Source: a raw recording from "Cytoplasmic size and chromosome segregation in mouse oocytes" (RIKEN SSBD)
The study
The authors artificially halve or double the cytoplasm of mouse oocytes, film them alongside controls, and test whether cytoplasmic size affects the acentrosomal spindle and chromosome segregation in meiosis I.

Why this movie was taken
It is one of many recordings made to compare oocytes of different cytoplasmic size. Whether this oocyte was halved, doubled or a control was not recorded, nor was its stage at the first frame. Left panel: confocal fluorescence, a maximum projection of 11 planes 4 µm apart, so depth is lost. The archive names no markers; green (EGFP channel) is probably spindle microtubules and magenta (mCherry channel) probably chromosomes, both inferred. Right panel: transmitted light, middle plane only. 0.119 µm per pixel; the field is 53 µm wide. 200 frames, about 5.02 min apart, 0 to 1000 min; 25 frames are missing and black. Jumps of the whole field are probably the microscope re-centring on the chromosomes. Images are smoothed, gamma 0.8, with fixed contrast per channel, so a weak channel may show mostly background; bleaching is uncorrected.

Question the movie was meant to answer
How do the green and magenta signals change in arrangement over time in this oocyte, for comparison with oocytes of other cytoplasmic sizes?

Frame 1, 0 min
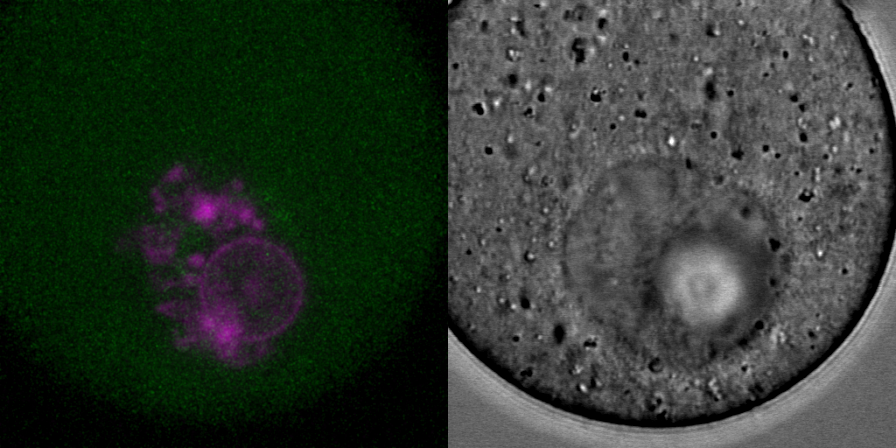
This is a mouse oocyte at the germinal-vesicle stage of prophase I; one frame cannot show whether it is still held in arrest or about to leave it. Its nucleus, the germinal vesicle, is intact: transmitted light shows a smooth, granule-free sphere about 26 µm across, with a large round nucleolus inside. The probable chromosome marker rims this nucleolus and gathers in clumps and strands beside it, so chromatin has not yet resolved into compact bivalents. In other work, such a perinucleolar rim goes with transcriptional silencing and competence to mature.

The probable microtubule marker is dim and diffuse through the cytoplasm, with no spindle, as expected while the envelope keeps chromosomes from the cytoplasm.

Normally, CDK1 activation breaks down the envelope, and microtubules then assemble around the chromosomes without centrosomes. Many acentriolar organizing centres and motors sort them into two poles, bivalents align, the spindle moves to the cortex, and homologues separate into egg and polar body. The study asks how cytoplasmic volume, which supplies spindle components and dilutes nuclear factors, affects spindle building and segregation.

The projected cytoplasm fits a circle about 58 µm across, with the nucleus 9–12 µm off its centre. Mouse oocytes are usually 70–80 µm (PMC4728387), so this cell holds roughly half the usual volume. That fits a halved oocyte, but a small or incompletely grown one cannot be excluded.

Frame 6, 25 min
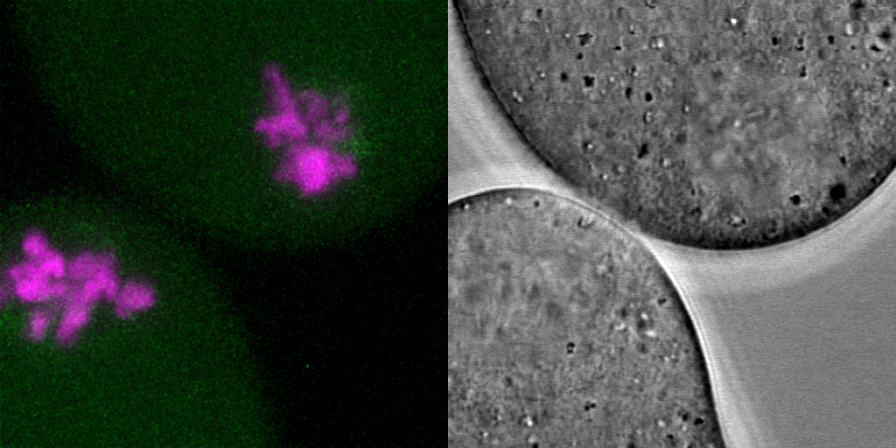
The oocyte resumes meiosis: its germinal vesicle breaks down within about 10 minutes. At 5 min the envelope was still a smooth, sharp circle; by 10 min its outline is ragged, and by 15 min only an ill-defined patch with few granules remains as nucleoplasm and cytoplasm mix. CDK1 probably drives this by phosphorylating lamins and nuclear pore proteins. The nucleolus disassembles in parallel: its chromatin rim shrinks from about 12 to 7 µm between 5 and 10 min, then collapses by 20 min. Chromatin draws together and brightens, consistent with condensation, though individual bivalents are not resolved.

The probable microtubule marker forms only a faint patch beside the chromosomes, about 1.3 times the surrounding cytoplasm at 25 min, so there is no spindle yet.

A neighbouring oocyte now shares the field. It has no visible nucleus and thick, bright chromosomes, but its microtubule signal is just as faint. Both cells are therefore near the start of assembly, which one leads cannot be judged, and the two must be followed separately.

Given this timing, the first oocyte was probably already leaving arrest at 0 min, not stably held there.

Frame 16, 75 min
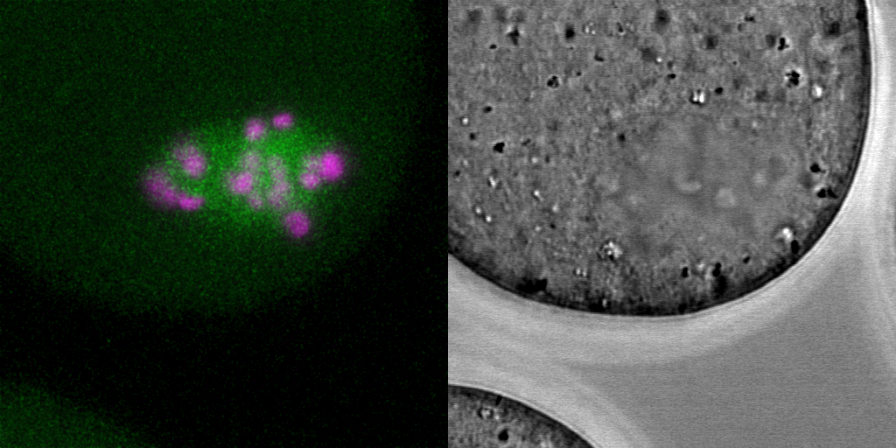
The oocyte has begun building its acentrosomal spindle, and its condensed chromosomes are separating into individual bodies, probably bivalents. The probable microtubule marker rises steeply among the chromosomes from about 30 min, only some 20 minutes after envelope breakdown, and levels off by about 55–65 min at roughly 2.6 times the surrounding cytoplasm. The clump opens by 45–50 min, and by 75 min the bodies span about 24 µm, up from about 15, many of them at the rim of a microtubule-rich mass. Small acentriolar organizing centres probably nucleate most of these microtubules; a Ran-GTP gradient surrounds chromatin but is dispensable for the first meiotic spindle in mouse oocytes (PMC2556383). The microtubules probably push and carry bivalents outward; in other mouse oocytes this leads to a ring-like belt. The projection cannot show which bodies lie above or below the mass. No paired poles are visible, so the elongated spread is not yet evidence of bipolarity.

The neighbour lags slightly. Its microtubule signal climbs about 5–10 min later, its chromosomes stay clumped until about 50 min inside a faint microtubule halo, then separate by 60–65 min, with one microtubule-rich projection. After the field shifts, only the first oocyte's chromosomes remain in view.

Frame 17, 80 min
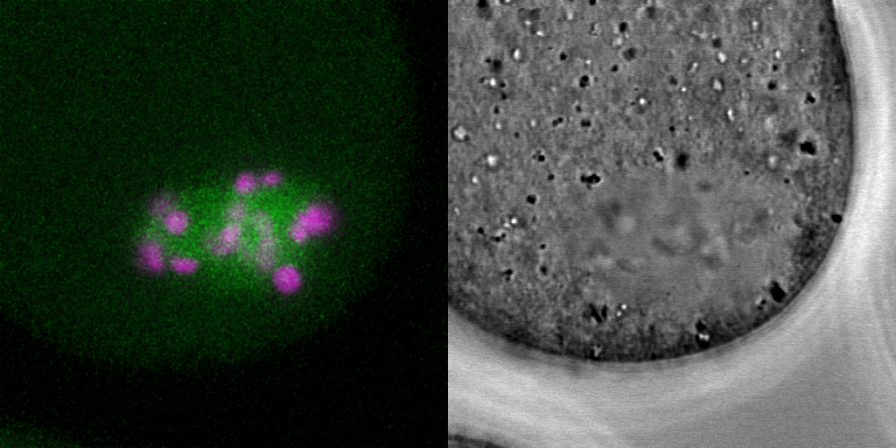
The oocyte is still in early prometaphase, and its chromosomes keep sorting over the microtubule-rich mass without taking on an axis. The outer chromosomes nearly all keep their relative positions, and their span stays near 24 µm. The exception is the group at the end farther from the nearby curved side of the cortex: it loosens into about four distinct bodies, one shifting roughly 2 µm relative to the others. Microtubule growth and motors on chromosome arms are probably prising this cluster apart, though rotation of the mass could look similar in projection.

The probable microtubule marker changes little and shows no paired poles, so bipolarity is not yet established. Transmitted light shows a granule-poor zone about 25 µm across around the chromosomes, suggesting that large organelles are kept out of the forming spindle region.

The cortex and chromosomes shift together, mostly through re-centring, and the granules suggest a different focal plane; this is not evidence of spindle migration.

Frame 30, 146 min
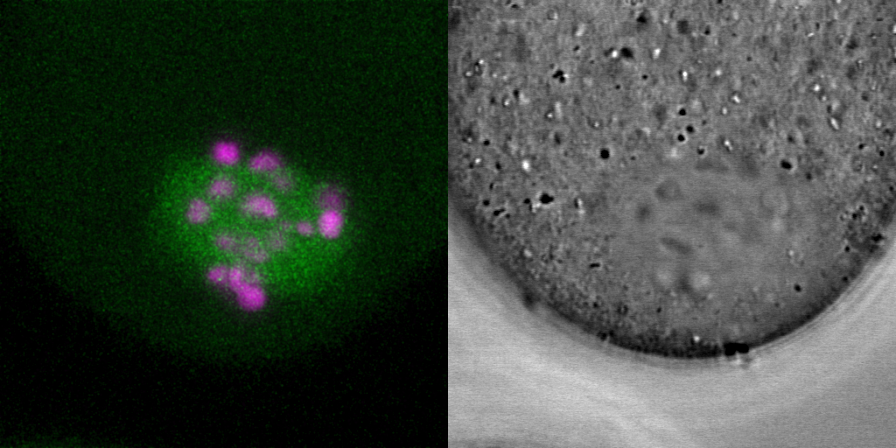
The oocyte's chromosomes move from a scattered, elongated array toward the ring-like prometaphase belt known from other mouse oocytes. Their spread stays about 23 µm long until 111 min, while outer bivalents line the edges of the microtubule mass. By 126 min it is compact, about 18 × 17 µm, and many form a loop around a chromosome-poor core. Microtubules now extend several micrometres beyond this loop, mostly toward the nearby cortex, and at 136 min more weakly on the opposite side. This would fit an obliquely viewed belt with microtubules emerging through both faces, an early hint of an axis.

By 146 min bodies again lie over the core and the loop is less clear. The belt may have tilted, or bivalents may be moving inward; the projection cannot separate these. Polar ejection forces and motors on the arms probably hold bivalents outward while microtubules sort.

Focused poles and a metaphase plate are still absent, about two hours after envelope breakdown. The chromosome group stays roughly 15 µm from the nearest visible cortex, so migration is not evident.

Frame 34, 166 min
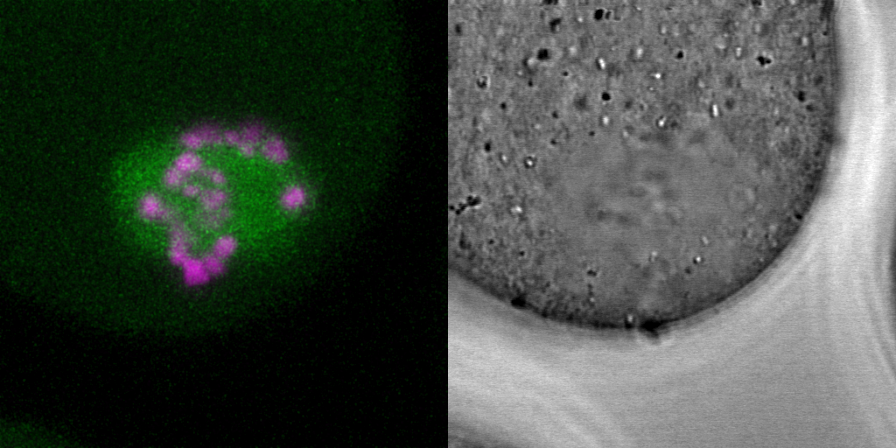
The oocyte's bivalents gather along the edge of the microtubule mass, continuing the move toward a prometaphase belt. Until 156 min they stay as scattered bodies; by 166 min many join an arc along one side, a cluster opposite and a loose band between. Their overall span remains about 19–20 µm, so this is redistribution rather than compaction. Chromosome-arm motors and growing microtubules are probably sliding bivalents along the surface.

The probable microtubule marker now fills a chromosome-poor region beside the band and extends a few micrometres beyond it on the other side. This strengthens the suggestion of an axis across the band. However, a bivalent remains at the far edge of the larger region, and neither end narrows to a focused pole, so bipolarity is not settled.

That bivalent's gap to the nearest visible cortex falls from roughly 12 to 8 µm. This could be early drift, but oocyte rotation or a changed focal plane could produce it too.

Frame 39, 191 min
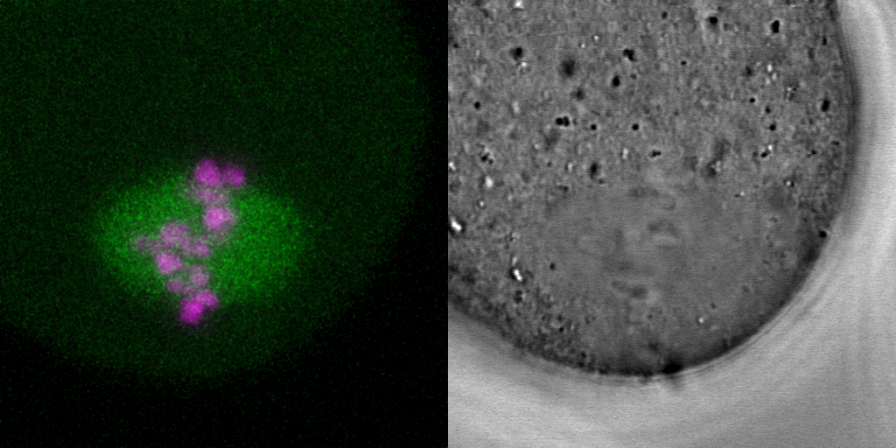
The oocyte's spindle now has a clear axis, and its bivalents are congressing toward its middle, about three hours after envelope breakdown. The lone bivalent stays near the cortex-facing end at 171 min, moves roughly 4 µm inward by 176 min and is no longer separate at 191 min, having probably joined the band. Chromosomes now occupy about 12 µm along the axis, down from 19–20, while the microtubule-rich mass remains about 25 µm long and extends beyond them on both sides.

This supports the suspected axis and suggests bipolarity. Plus-end-directed sorting by kinesin-5 and arm motors, with early kinetochore attachments, probably drives it. A belt turning edge-on could add to the narrowing, but the inward move of one bivalent favours real congression.

The ends stay broad and the band is loose and slanted, so this is late prometaphase, not metaphase. The bivalent's earlier approach to the cortex now looks unrelated to migration, since the spindle's near end has not clearly come closer.

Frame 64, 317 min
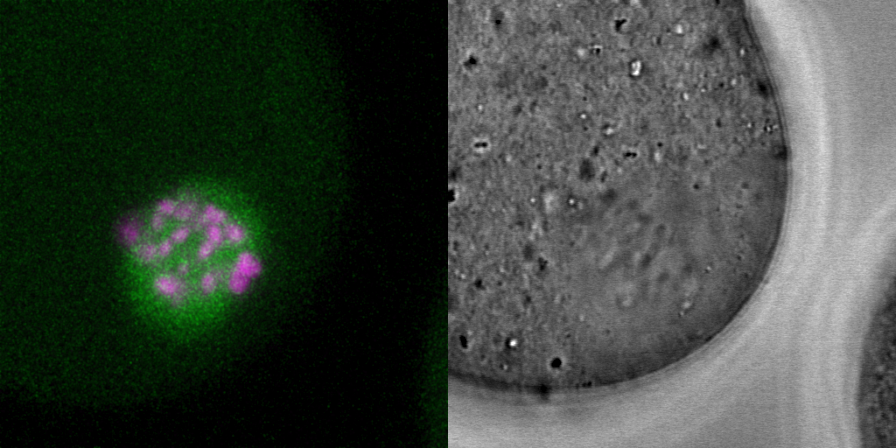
The oocyte has a stable bipolar spindle by 296 min and holds its bivalents in a loose, metaphase-like plate nearly five hours after envelope breakdown. At 211 and 296 min the bivalents form a band only about 8–10 µm deep along the axis, midway in a broad-ended, barrel-like microtubule mass about 23–25 µm long. Many are stretched along that axis at 281–296 min, suggesting that the kinetochores of paired homologues are pulled toward opposite ends while cohesin-protected crossovers hold them together.

The spindle also turns in the image by about 60° between 191 and 296 min, but the direction from the cell's centre to the chromosomes turns by about as much. The axis therefore keeps an angle of roughly 65–90° to that radius and stays nearly parallel to the nearest cortex. Either the whole oocyte rotates or the spindle glides along the cortex. The band widens and narrows meanwhile, and by 317 min the spindle looks rounder, with bivalents scattered across roughly 17 × 13 µm. This is probably a tilted plate seen more face-on, not lost alignment, though some bivalents may still be oscillating.

No homologue sets separate, so anaphase has not begun; checkpoint and APC/C state cannot be read here. The centre of the chromosome group comes closer to the cell's projected edge, from about 16 µm at 191–211 min to 13–14 µm at 281–317 min. This fits slow outward migration of the spindle, although rolling of the cell could add to it.

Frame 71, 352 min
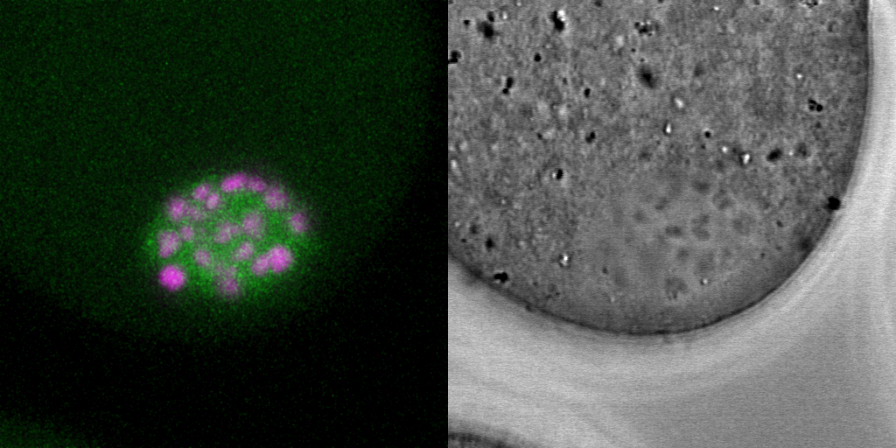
The oocyte's spindle keeps tilting until its metaphase-like plate is seen almost face-on, supporting the earlier reading that the bivalents had not scattered. Through 332 min, microtubules still extend past the chromosomes toward the nearest cortex and on the opposite side. By 352 min they barely do, and the projected spindle length falls from about 21 to 16 µm while the bivalents spread over 18 × 14 µm. Most bivalents now look round, as stretched ones would end-on, and many appear together in the single transmitted-light plane, which favours a plate over dispersal through depth. True spindle shortening could contribute.

Some 17–20 bodies can be distinguished, close to the 20 bivalents of a mouse oocyte. Homologues remain together, so there is still no anaphase.

The turning is probably driven by cytoplasmic actin forces or whole-cell rotation. The chromosome group's centre now lies about 12 µm from the cell's projected edge, down from about 14 at 317 min. The step is small, but it continues the approach that began after about 211 min, as slow actin-driven migration would. A projection cannot separate this from rolling of the cell.

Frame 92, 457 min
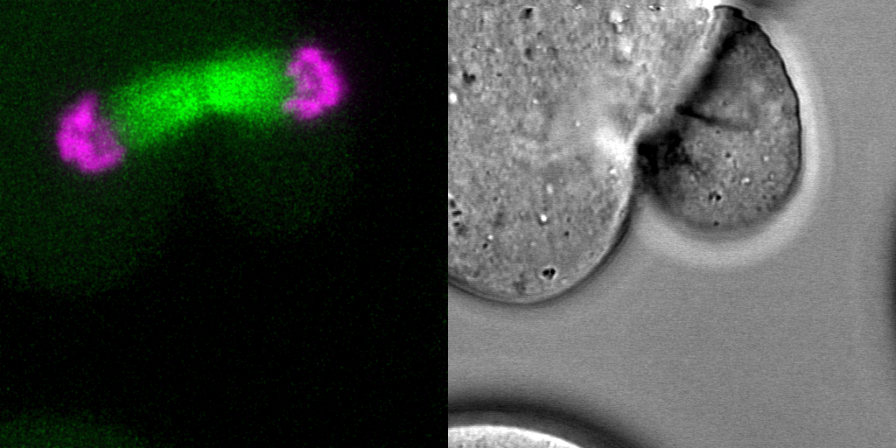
The oocyte enters anaphase I and divides very asymmetrically, about seven hours after envelope breakdown. Its spindle first turns back to a side view, roughly 22–24 µm long at 402–432 min with bivalents still in one central group, so the earlier apparent shortening was mostly tilt. The group has also kept approaching the cell's edge, its centre about 11 µm away by 432 min.

Between 432 and 442 min the homologues part, probably as APC/C activates separase, which cleaves cohesin along chromosome arms. The two sets lie about 18 µm apart at 442 min, 23 at 447 and 28 at 457, each compacting to about 8–9 µm. No laggard is visible between them, but equal counts cannot be verified.

The spindle lies nearly parallel to the nearby cortex at 432–442 min, and the cortex furrows beside the midzone at 442 min. By 457 min a lobe of about 20 × 26 µm, the forming polar body, encloses one set; it holds only about 5% of the oocyte's volume. In other mouse oocytes, Cdk1 inactivation triggers actin that pushes the anaphase spindle into such a protrusion (PMC6168559). The probable microtubule marker roughly doubles in the space between the sets from 442 to 452 min while the cytoplasm hardly changes, consistent with antiparallel bundling that drives elongation and guides cytokinesis; imaging depth may contribute. The midzone still crosses the furrow, so abscission is incomplete.

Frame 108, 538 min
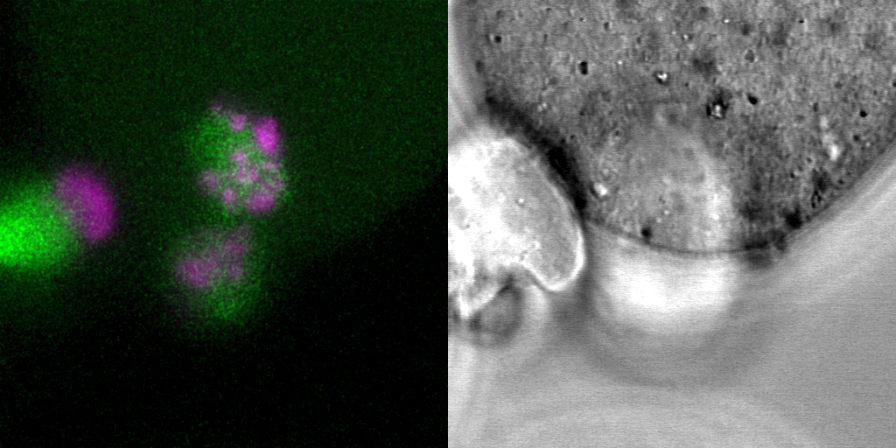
The oocyte completes furrow ingression and goes straight from meiosis I toward meiosis II, with no nucleus visibly re-forming. The homologue sets move only from about 28 to 30 µm apart between 457 and 467 min, then stay at 28–30 µm to 523 min, so spindle elongation was nearly over. The furrow instead squeezes the midzone into two cones joined by a narrow waist. A dark gap at the waist from about 467 to 503 min fits a midbody packed with bundling proteins. The microtubules then fade, first on the oocyte side, leaving a thread about 1 µm wide at 513–518 min and barely a trace at 523 min, while a microtubule mass remains in the polar body; abscission itself cannot be seen.

At 523 min the oocyte's chromosomes loosen, and by 538 min separate bodies, probably dyads, spread over about 10 × 14 µm on a new microtubule mass without clear poles. Rising CDK1 activity probably drives this early meiosis II assembly. The polar body's chromosomes also loosen beside microtubules. The two sets now lie only about 13 µm apart in projection, because the polar body, seen as a bright out-of-focus glow, slides over the edge of the oocyte at another depth.

The chromosome cap and bright microtubules entering beside them probably belong to a neighbour still dividing.

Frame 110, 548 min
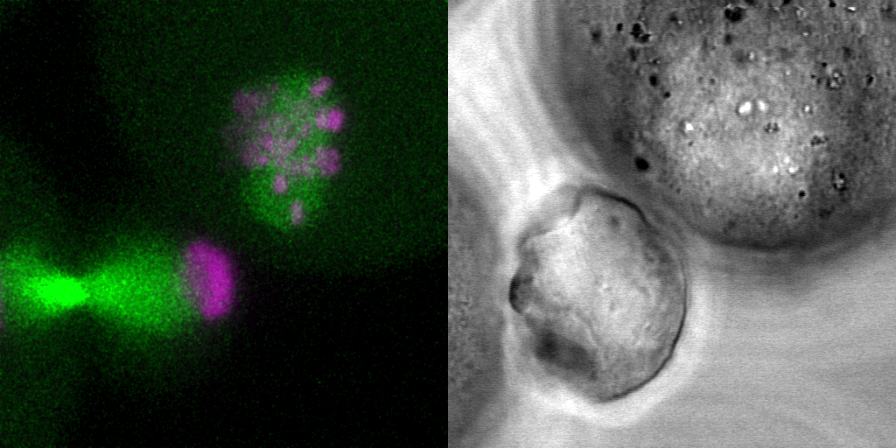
The oocyte continues assembling microtubules around its chromosomes without re-forming a visible nucleus, while its two homologue sets come to overlap in projection. Their 13 µm separation at 538 min is mostly gone by 543 min, and by 548 min one group about 13 × 18 µm, with distinct bodies at its edge and blurrier ones opposite, covers a broad microtubule mass. The polar body's bright out-of-focus glow no longer sits beside the cortex; at 543–548 min it lies inside the oocyte's outline, over the chromosomes. The oocyte has therefore probably rotated so that the polar body lies above or below its chromosomes. That still-visible body argues against re-absorption. Because both sets overlap, this mass should not be measured as a single meiosis II spindle.

The neighbour is completing meiosis I: its compact chromosome cap sits at the far side of a polar body about 21 × 26 µm, and its midzone narrows to a bright waist at the neck. Bundled antiparallel microtubules are probably being compressed by the actomyosin ring. It trails the first oocyte by roughly 80 minutes.

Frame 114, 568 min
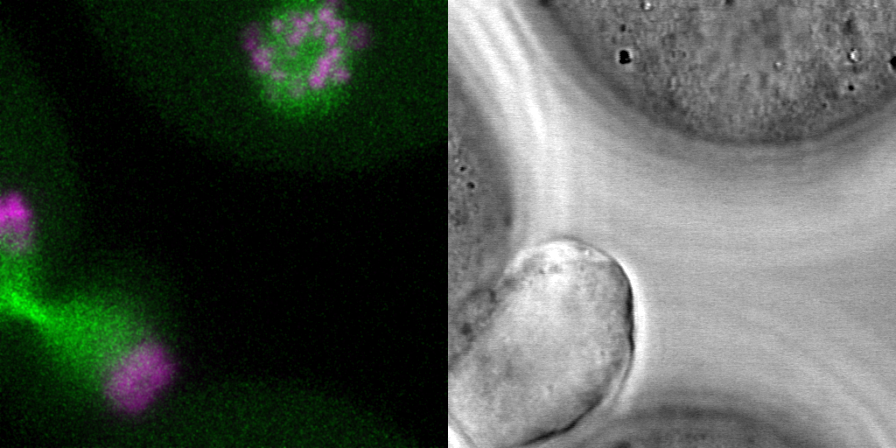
The first oocyte appears to be arranging its chromosomes into the belt of early meiosis II, 45 minutes after they loosened. Its probable dyads lie scattered over the microtubule mass at 563 min. By 568 min they form a ring about 14 µm across around a microtubule-filled, chromosome-poor core, cut off by the field edge. As in meiosis I, arm motors and microtubule growth probably push them outward. At 553 min, two or three dim, blurred bodies lie 8–12 µm from the main group, within the bright out-of-focus glow of the polar body. These are probably polar body chromosomes at another depth, which favours overlap over re-absorption; the glow and the dim bodies are both gone by 563 min, as expected if rotation carried the polar body on. The ring appears in only one frame, so it remains tentative.

The neighbour's furrow continues compressing its midzone, which dims and thins into a slanting strand. The polar body's chromosomes change from a flat cap to a rounder, dimmer mass about 8 µm across, perhaps loosening or turning. Both homologue sets are visible by 568 min, about 25 µm apart. Microtubules still connect them, so abscission is incomplete. The division axis also turns, probably through cell rotation.

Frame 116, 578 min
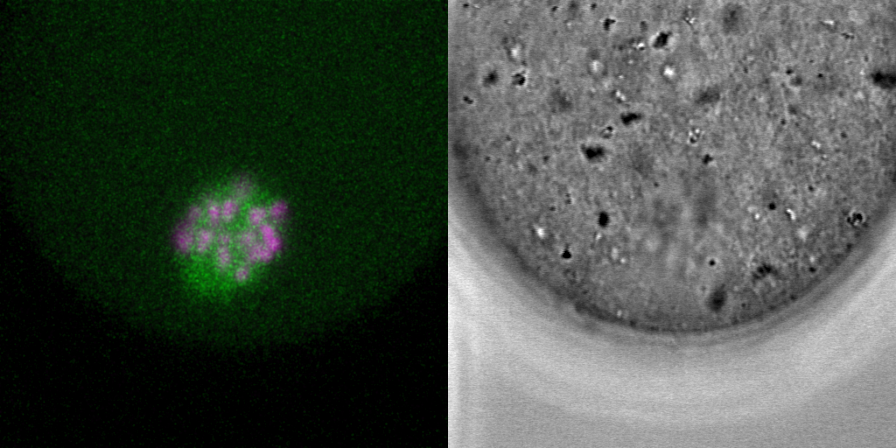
The first oocyte keeps its probable dyads spread over a meiosis II microtubule mass without clear poles, but the belt suggested at 568 min does not hold. Bodies again lie across the core at 573 and 578 min, so the ring was probably a brief arrangement or a favourable view. The group stays about 12–14 µm across. Either dyads are shuffling over the mass or a belt is being seen obliquely; the projection cannot decide. Microtubules extend a few micrometres past them on the cortical side in all three frames. This could be the start of an axis, but no clear opposite pole appears.

Re-centring now shows the whole group. About 15 bodies can be distinguished, closer to the 20 dyads of one set than to both sets combined. This further weakens re-absorption, although overlapping bodies may be hidden and no polar body is recognisable here. The chromosomes stay about 5–7 µm from the nearest visible cortex, with no sustained approach. The neighbour leaves view before its abscission can be judged.

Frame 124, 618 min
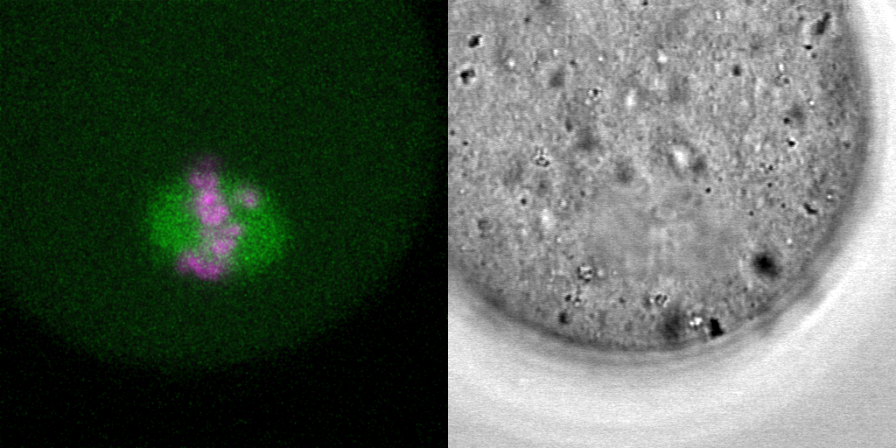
The oocyte now has a bipolar meiosis II spindle with its probable dyads gathered into a loose, metaphase-like plate. By 588 min, about 65 minutes after they loosened, they form a band roughly 6–7 µm deep across the middle of a broad-ended microtubule mass about 15–16 µm long. The mass measures about 17 µm at 613–618 min, versus 22–25 µm in meiosis I. Kinetochore attachments and motors probably centre the dyads between opposing poles. One body still lies off the band at 618 min, so alignment is incomplete.

The spindle also turns: its axis points steeply at the nearby cortex at 588–593 min and lies nearly parallel to it by 603–613 min. Meanwhile, the band opens into scattered bodies at 598–603 min, then closes, fitting a tilting plate.

One compact spindle with one band further weakens re-absorption. The chromosomes have not clearly approached the cortex, and sister chromatids have not separated into two sets; metaphase II arrest cannot yet be judged.

